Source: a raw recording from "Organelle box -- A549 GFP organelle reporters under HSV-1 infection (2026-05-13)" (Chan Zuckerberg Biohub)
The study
Live A549 human lung adenocarcinoma cells, each well carrying one GFP-tagged organelle marker, are imaged uninfected or with mCherry-tagged herpes simplex virus 1 (HSV-1) at MOI 3. For this marker there are 16 fields from the infected well and 9 from an uninfected control well (A3).

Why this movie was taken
It is one of many fields in a systematic collection and was not chosen for what it shows. This field received virus. Four panels: top left, GFP-LAMP1 (lysosome marker), a maximum projection that may not span the full cell depth; top right, label-free phase, one plane; bottom left, virus mCherry, which fills infected cells, one plane; bottom right, Hoechst (DNA), one plane. Spinning-disk confocal, 0.352 µm per pixel. Eight frames, at 0, 3, 6, 9, 12, 15, 18 and 21 h after virus was added; cells can move, divide or detach unseen between frames. Fluorescence is shown at fixed contrast with gamma 0.7, and the brightest parts can saturate. There is no correction for bleaching, drift or focus. Fields of one well may overlap and are not independent replicates.

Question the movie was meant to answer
Do the LAMP1 signal, cell shape, nuclei and viral mCherry change over 21 h after virus is added, and if so when and in which cells?

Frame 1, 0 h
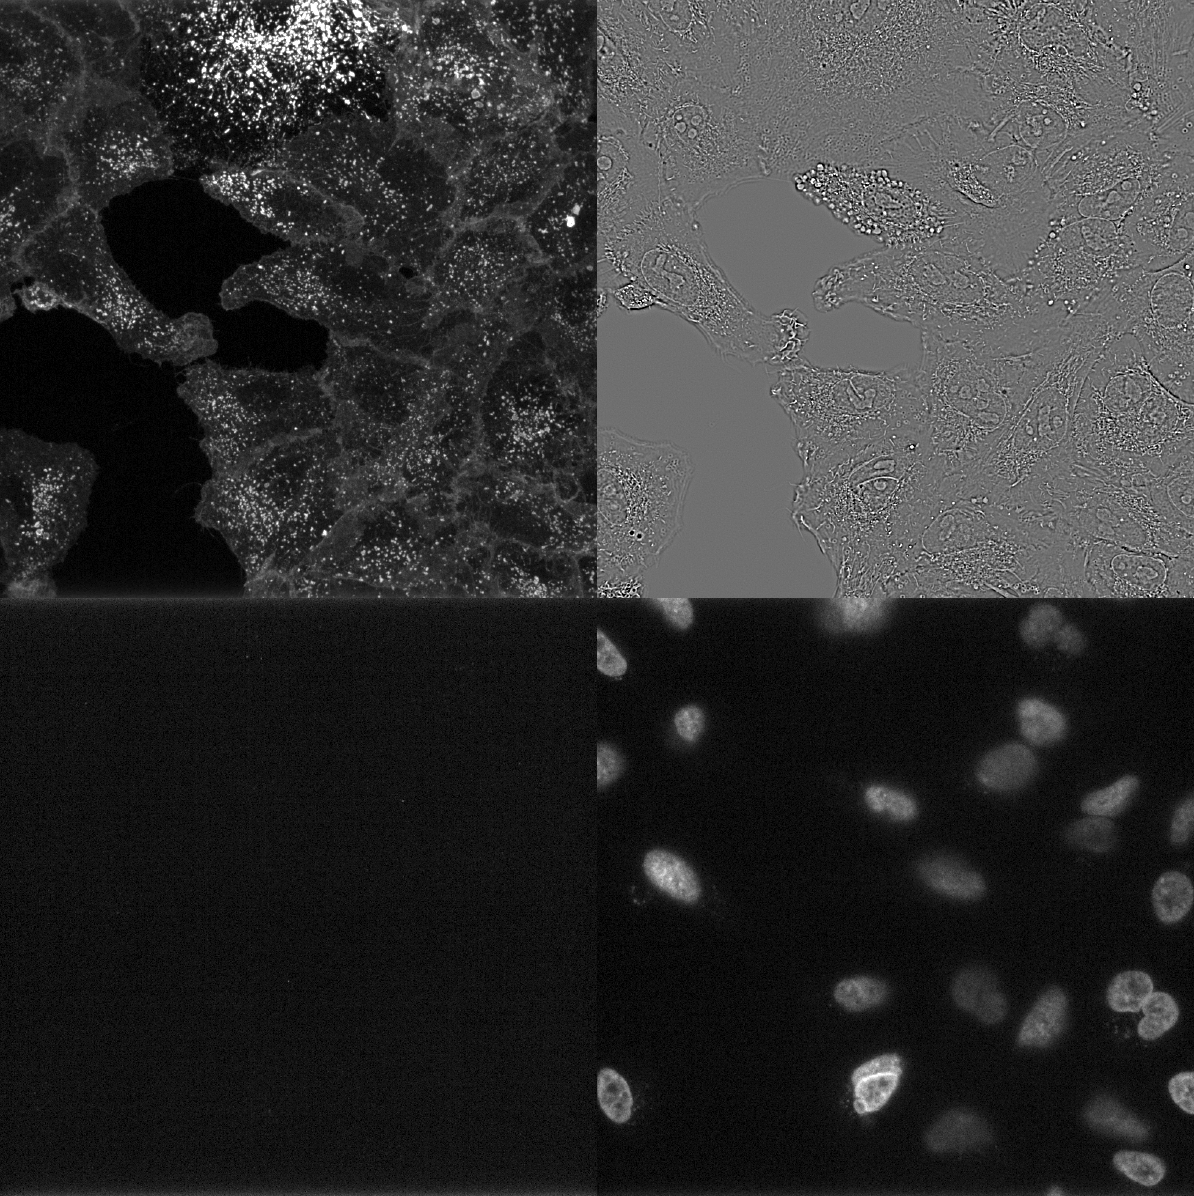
These are A549 cells, an alveolar epithelial tumour line, growing as a flat sheet that still has open gaps. LAMP1 is a heavily glycosylated membrane protein of late endosomes and lysosomes, the acidic compartments that digest endocytosed and autophagic cargo. Motors move these organelles along microtubules, and some LAMP1 also reaches the plasma membrane. HSV-1 is known to send its capsids along microtubules to the nucleus, where its DNA is transcribed and replicated. The experiment asks whether lysosomes, cell shape and nuclei change as viral mCherry builds up.

At 0 h the cells look essentially uninfected. No cell contains mCherry above background, as expected before viral genes are expressed; this does not show whether virions have already attached or entered. LAMP1 marks many separate puncta, often denser near nuclei, with a weaker haze and cell-border signal that is probably surface LAMP1. One large cell carries far brighter puncta than its neighbours, probably from higher reporter expression. Most cells are well spread, and their nuclei are mostly smooth ovals, with a few lobed, paired or folded; some dimmer, blurred ones may lie outside the Hoechst plane. One cell beside the gap is already studded with refractile beads, densest along its margin, which are probably plasma-membrane blebs of a contracting cell. Uninfected cells in the control well do the same, so this trait cannot later be credited to viral gene expression.

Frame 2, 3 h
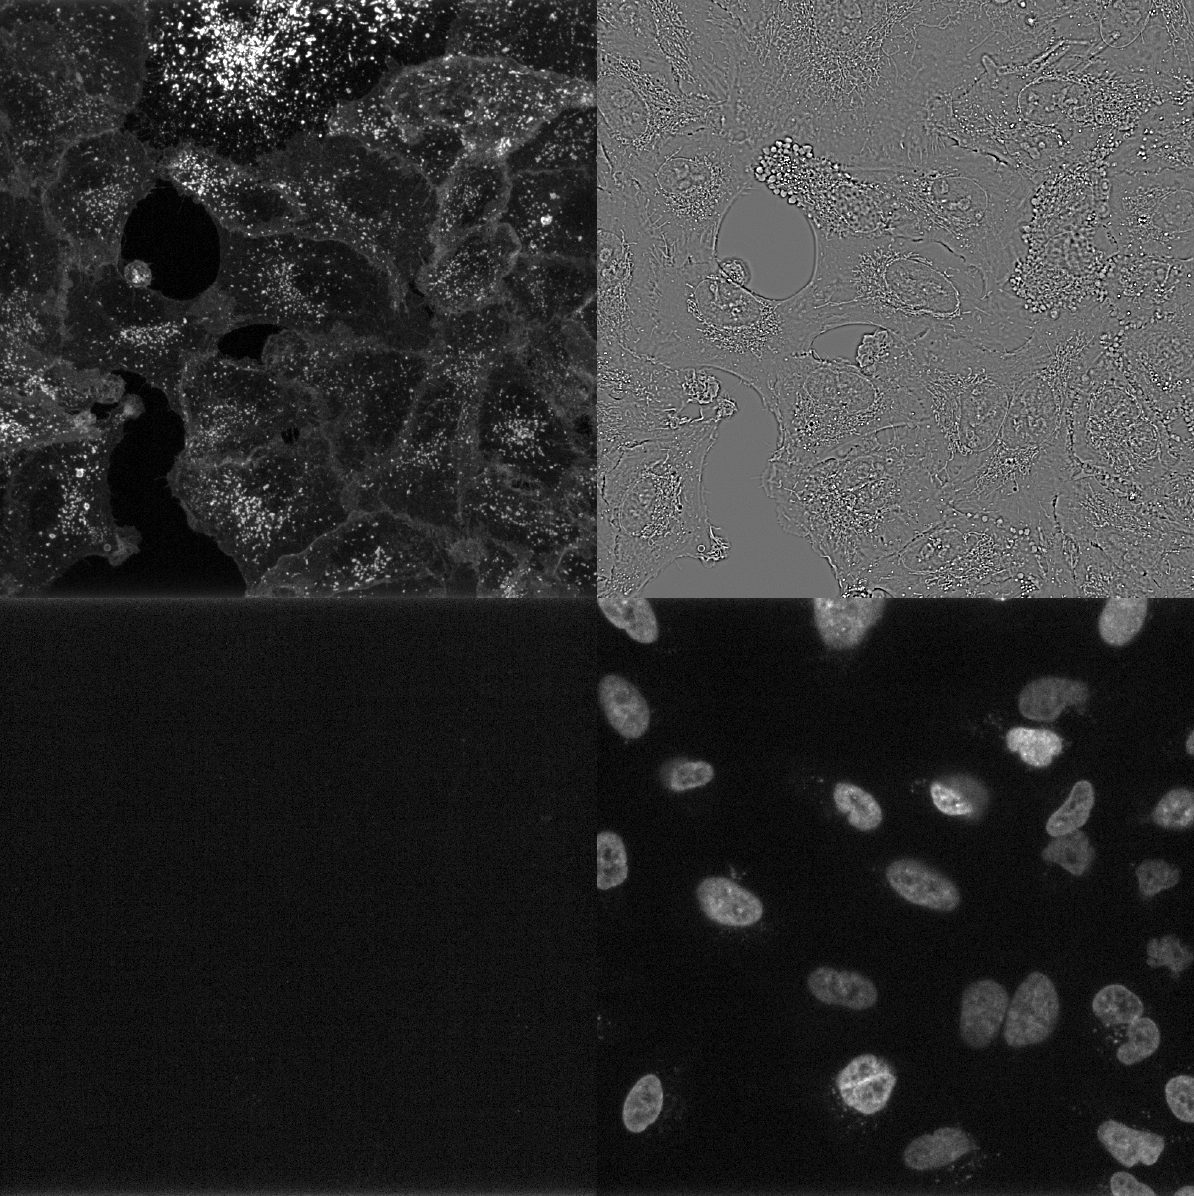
The cells are still closing their gaps and show no detectable viral gene product. Between 0 and 3 h, cells around the opening have advanced into it, and the cell that stood alone across the gap now has neighbours close beside it. What remains is two small holes with smooth, inward-curving margins and a narrower channel. Actin-driven lamellipodia probably do this, with margin tension rounding the holes, as in other epithelial sheets. Knobby, LAMP1-positive tips at several free edges may be ruffles or retracting ends.

mCherry remains at background in every cell, so capsids may already be at nuclei, but reporter protein has not accumulated. LAMP1 is still punctate and often perinuclear, and the very bright cell persists, so lysosomes show no clear shared response. To the right, two adjoining cells are now also contracted and rimmed with bleb-like beads, but without mCherry this cannot be tied to infection. Nuclei look sharper and more textured, most likely from better focus rather than viral chromatin remodelling.

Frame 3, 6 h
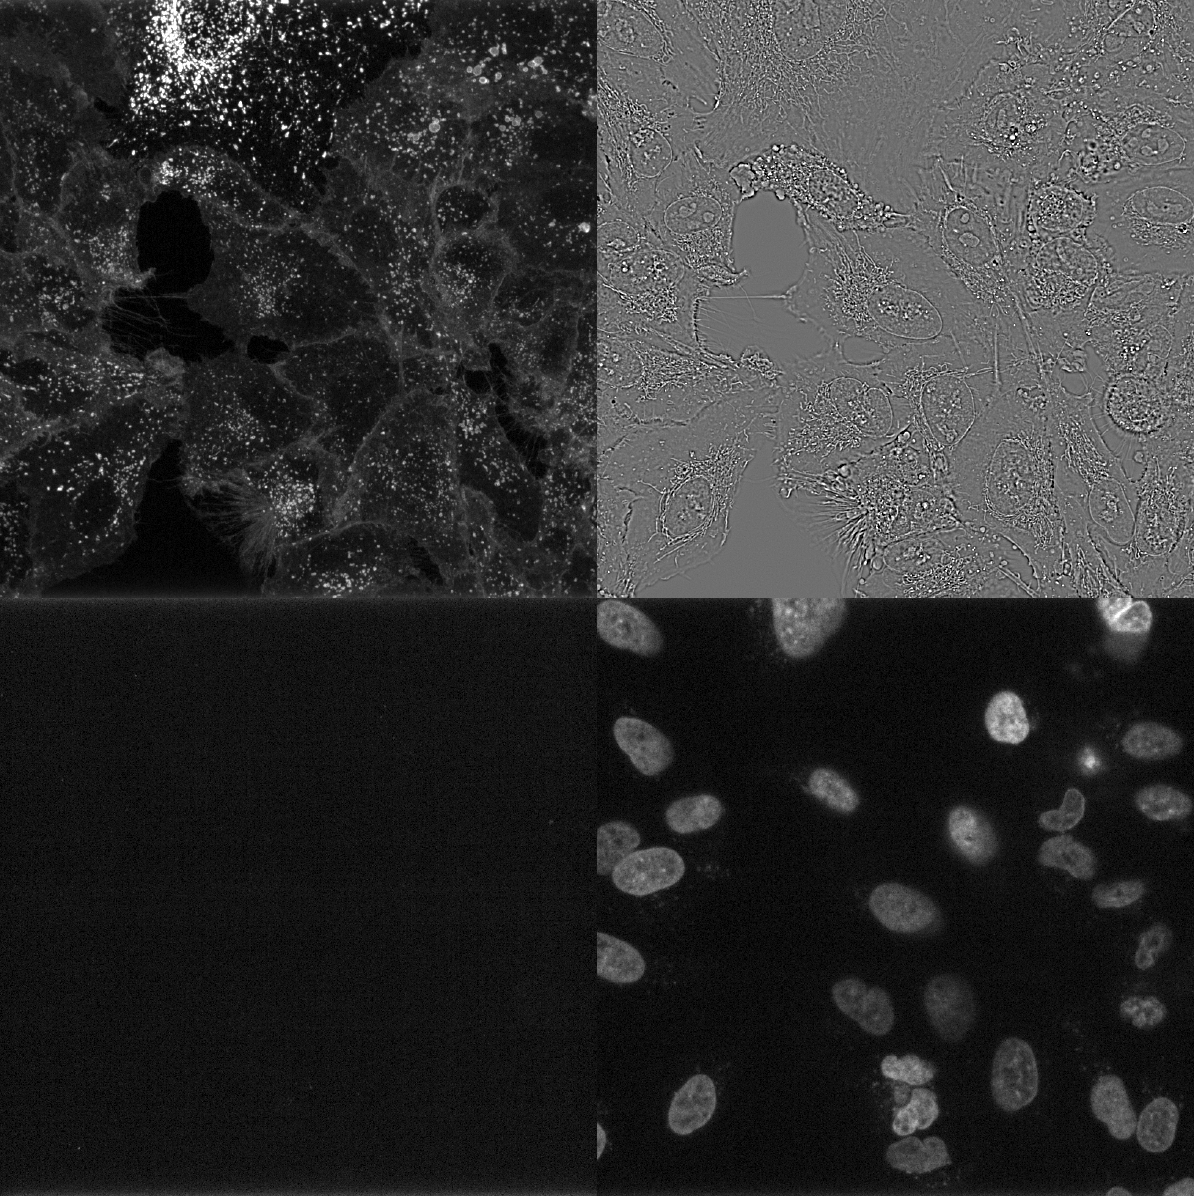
HSV-1 gene expression may be starting in one cell while the sheet loosens in some places and seals in others. Among the cells to the right, where fibre-lined gaps have opened, a newly rounded cell carries a cell-sized patch of mCherry only just above background. Its nucleus is mottled and irregular. Rounding and the first reporter therefore appear in the same 3 h interval here, and their order cannot be told.

Elsewhere cells show no detectable mCherry. Cells from both sides now meet across the middle of the lower channel, and the upper hole has narrowed. Just below that hole, though, a new gap has opened where a cell appears to have moved back toward its neighbours, leaving thin LAMP1-positive strands, probably retraction fibres still anchored to the dish. A lower-central cell has pulled in its edge behind a fan of similar fibres. The folded nucleus there appears replaced by clustered lobes, perhaps deformed by contraction.

Actomyosin contraction or weaker adhesion could do this. HSV-1 is known to cause retraction and rounding, but ordinary migration or stress remains possible in mCherry-negative cells. In the upper-right cells, a few LAMP1 structures are now enlarged rings, suggesting swollen endolysosomes, while most cells keep small puncta. A compact, bright DNA body nearby may be a dying cell.

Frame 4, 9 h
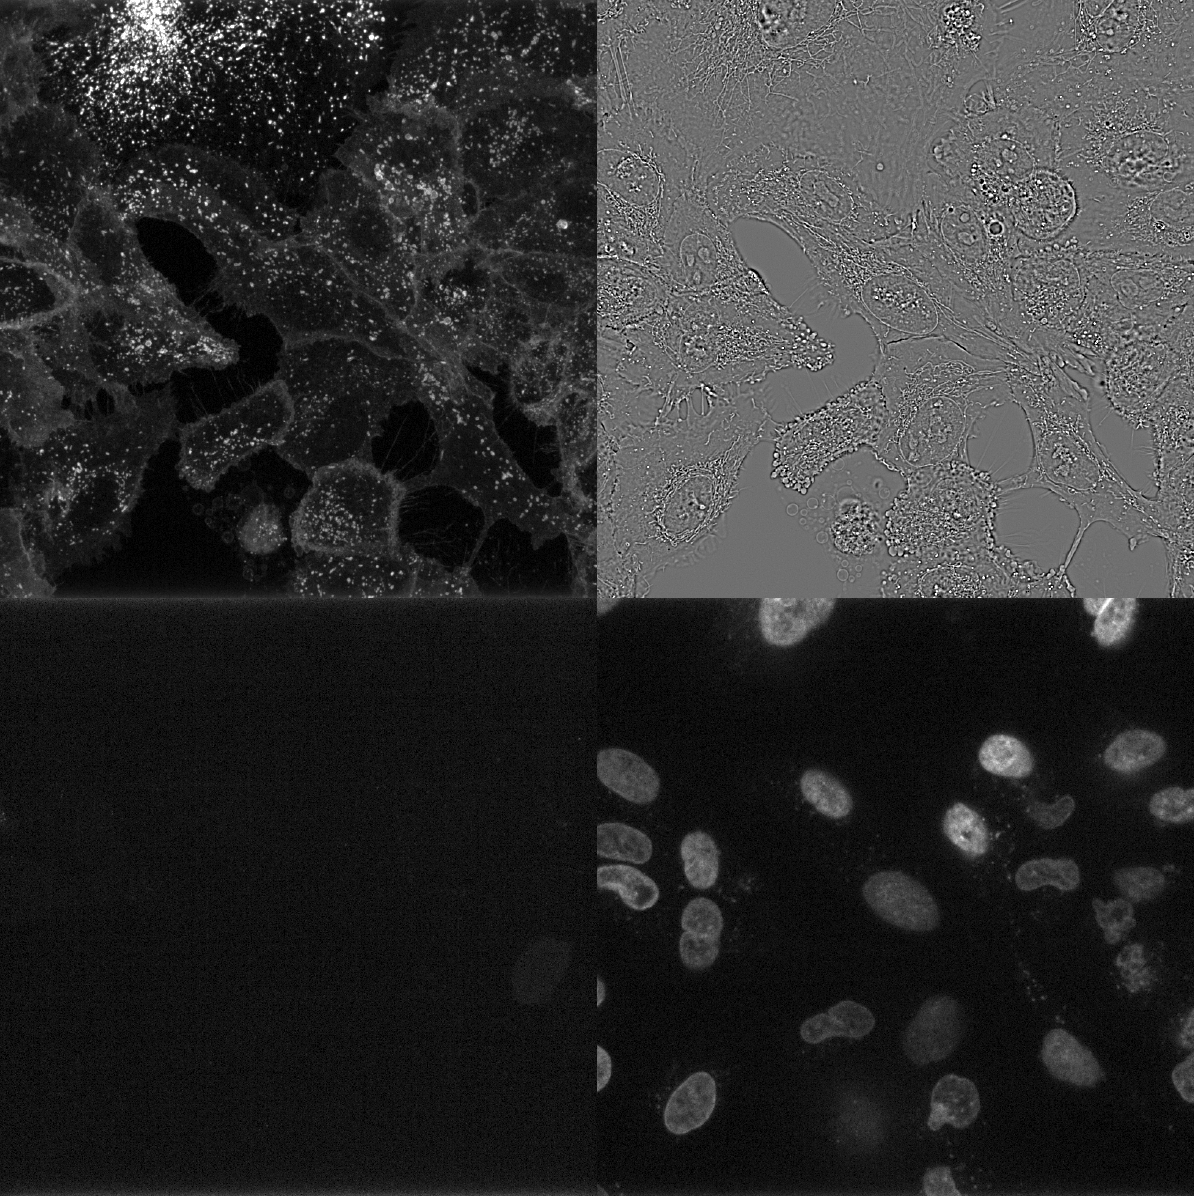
HSV-1 gene expression has now become clear in one cell: a compact, rounded cell among those at the right shows mCherry across its body. Its nucleus is mottled and irregular, and LAMP1 forms rings and clumps around it. It is probably the cell that had rounded there by 6 h with a trace of signal, so its reporter is rising while it stays round. At the left edge a second, much weaker mCherry patch overlies a bent nucleus whose chromatin already lines part of its rim. Replication-compartment growth could explain this, and it coincides with the first faint reporter.

The sheet is loosening more widely, in cells still without mCherry. Contacts made earlier in the lower channel have not held, and fibre-spanned gaps have opened lower right. Two lower-central cells have contracted into dense, granular bodies, and beside them another is a shrunken, blebbing body with only blurred DNA, probably dying or lifting off. These cells may be infected below detection, or simply stressed.

Meanwhile, the beaded cell beside the upper gap has flattened and lost its blebs, so that contraction was reversible. The largest LAMP1 rings at upper right have gone, though one cell there still holds a clump of smaller ones, so the swelling is subsiding rather than spreading.

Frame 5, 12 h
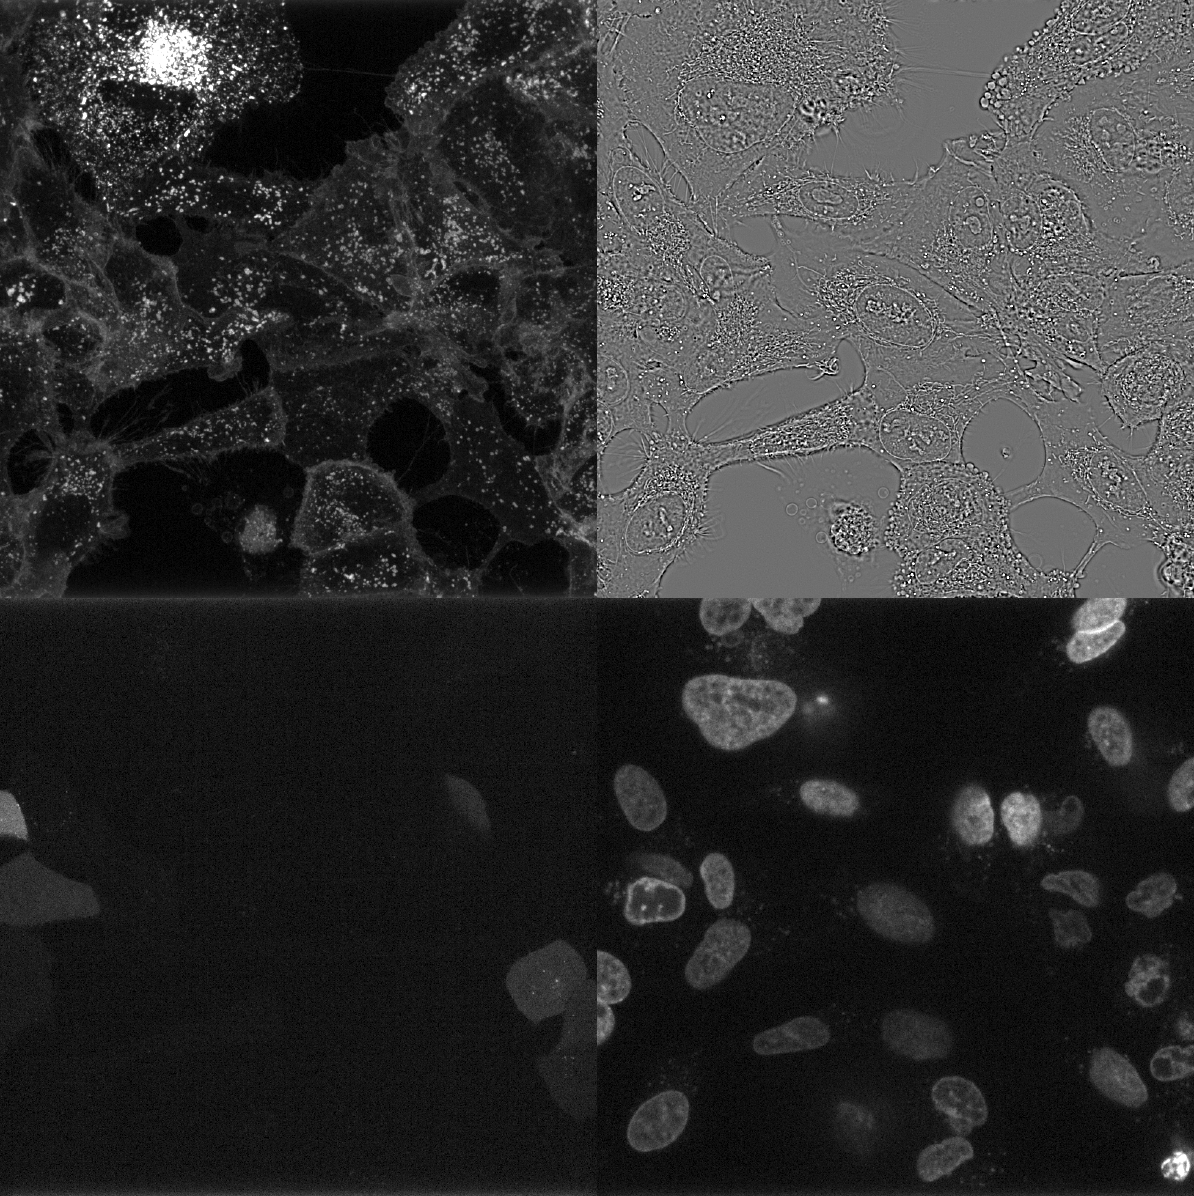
HSV-1 gene expression is now spreading through the population out of step. mCherry has risen in the compact right-hand cell, with small bright puncta inside it, and appeared in a neighbour below it, in three cells at the left edge and in an upper-right sliver. Much weaker signal fills another left-hand cell, the top-right corner and the stretched lower-central cell. This asynchrony probably reflects different viral doses or times of entry rather than cell-to-cell spread. In at least three mCherry-positive cells, chromatin now lines a hollowed nucleus, clearest at the left. That pattern fits HSV-1 replication compartments pushing host DNA outward, as known from other cells (PMC6832731). In the weakly positive left cell, a faint arc of tiny mCherry puncta follows the edge of a smooth nucleus; they could be virus-related particles at the nuclear rim or reporter aggregates. LAMP1 near the hollow left nucleus is coarsely clumped, but mCherry-positive cells share no lysosomal change.

Cells with little or no mCherry are still remodelling. The very bright LAMP1 cell has drawn in, opening a gap, while the upper hole has nearly closed. The granular lower-central cell has stretched into a bridge and its lobed nucleus smoothed; because it is now faintly positive, it can respread during early viral gene expression. At the lower right, a rounded cell holds bright, clumped DNA and is probably dying.

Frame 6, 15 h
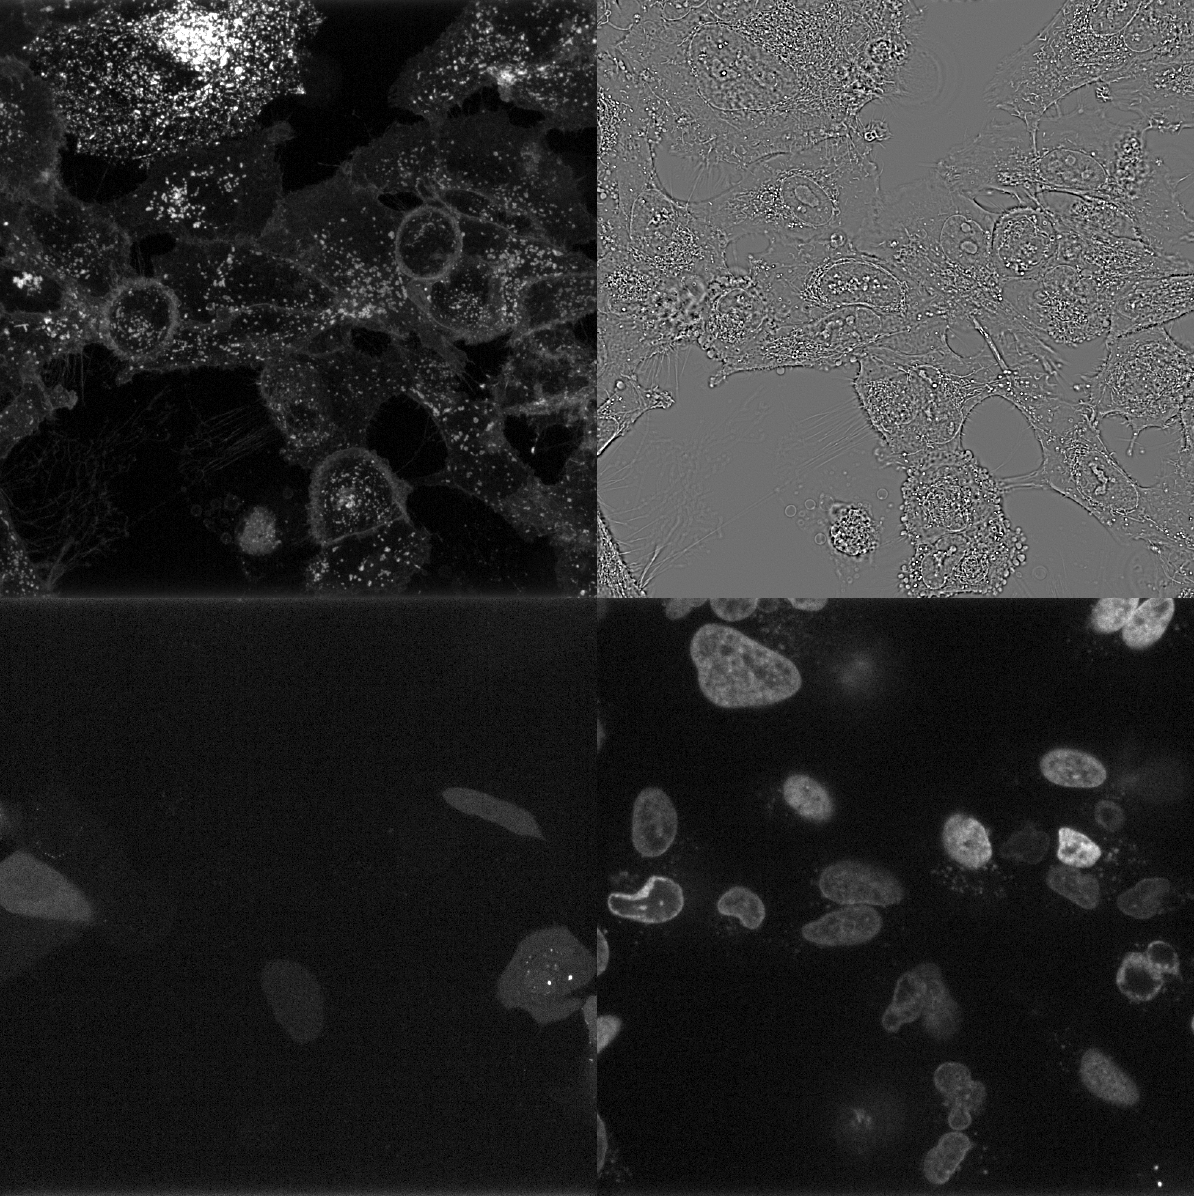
HSV-1 is now remodelling infected cells more strongly, although reporter gain remains modest. In the compact right-hand cell, chromatin has been pushed to the margins of two hollow nuclear lobes, as expected if replication compartments have expanded. Bright mCherry puncta there may be protein clusters, but their identity is unclear. The bent left-edge nucleus keeps its DNA rim, and the thin upper-right cell has gained mCherry around a small, ring-like nucleus. In the weakly positive left cell, the arc of tiny puncta still follows the rim of its smooth nucleus.

The lower-central bridge has let go and drawn toward the cells on its right, leaving fibres on the dish. Its retracted cell is probably the one there whose mCherry has now risen clearly, with a folded nucleus, so the 12 h respreading was only temporary and its second contraction came with rising reporter. The lower-left cell has also left its footprint, by migration or detachment.

Three cells with little or no mCherry have rounded, outlined by surface LAMP1. The lowest one's LAMP1 puncta cluster centrally and its nucleus is multilobed; undetected infection or stress could explain this. Lysosomes in mCherry-positive cells still show no shared response.

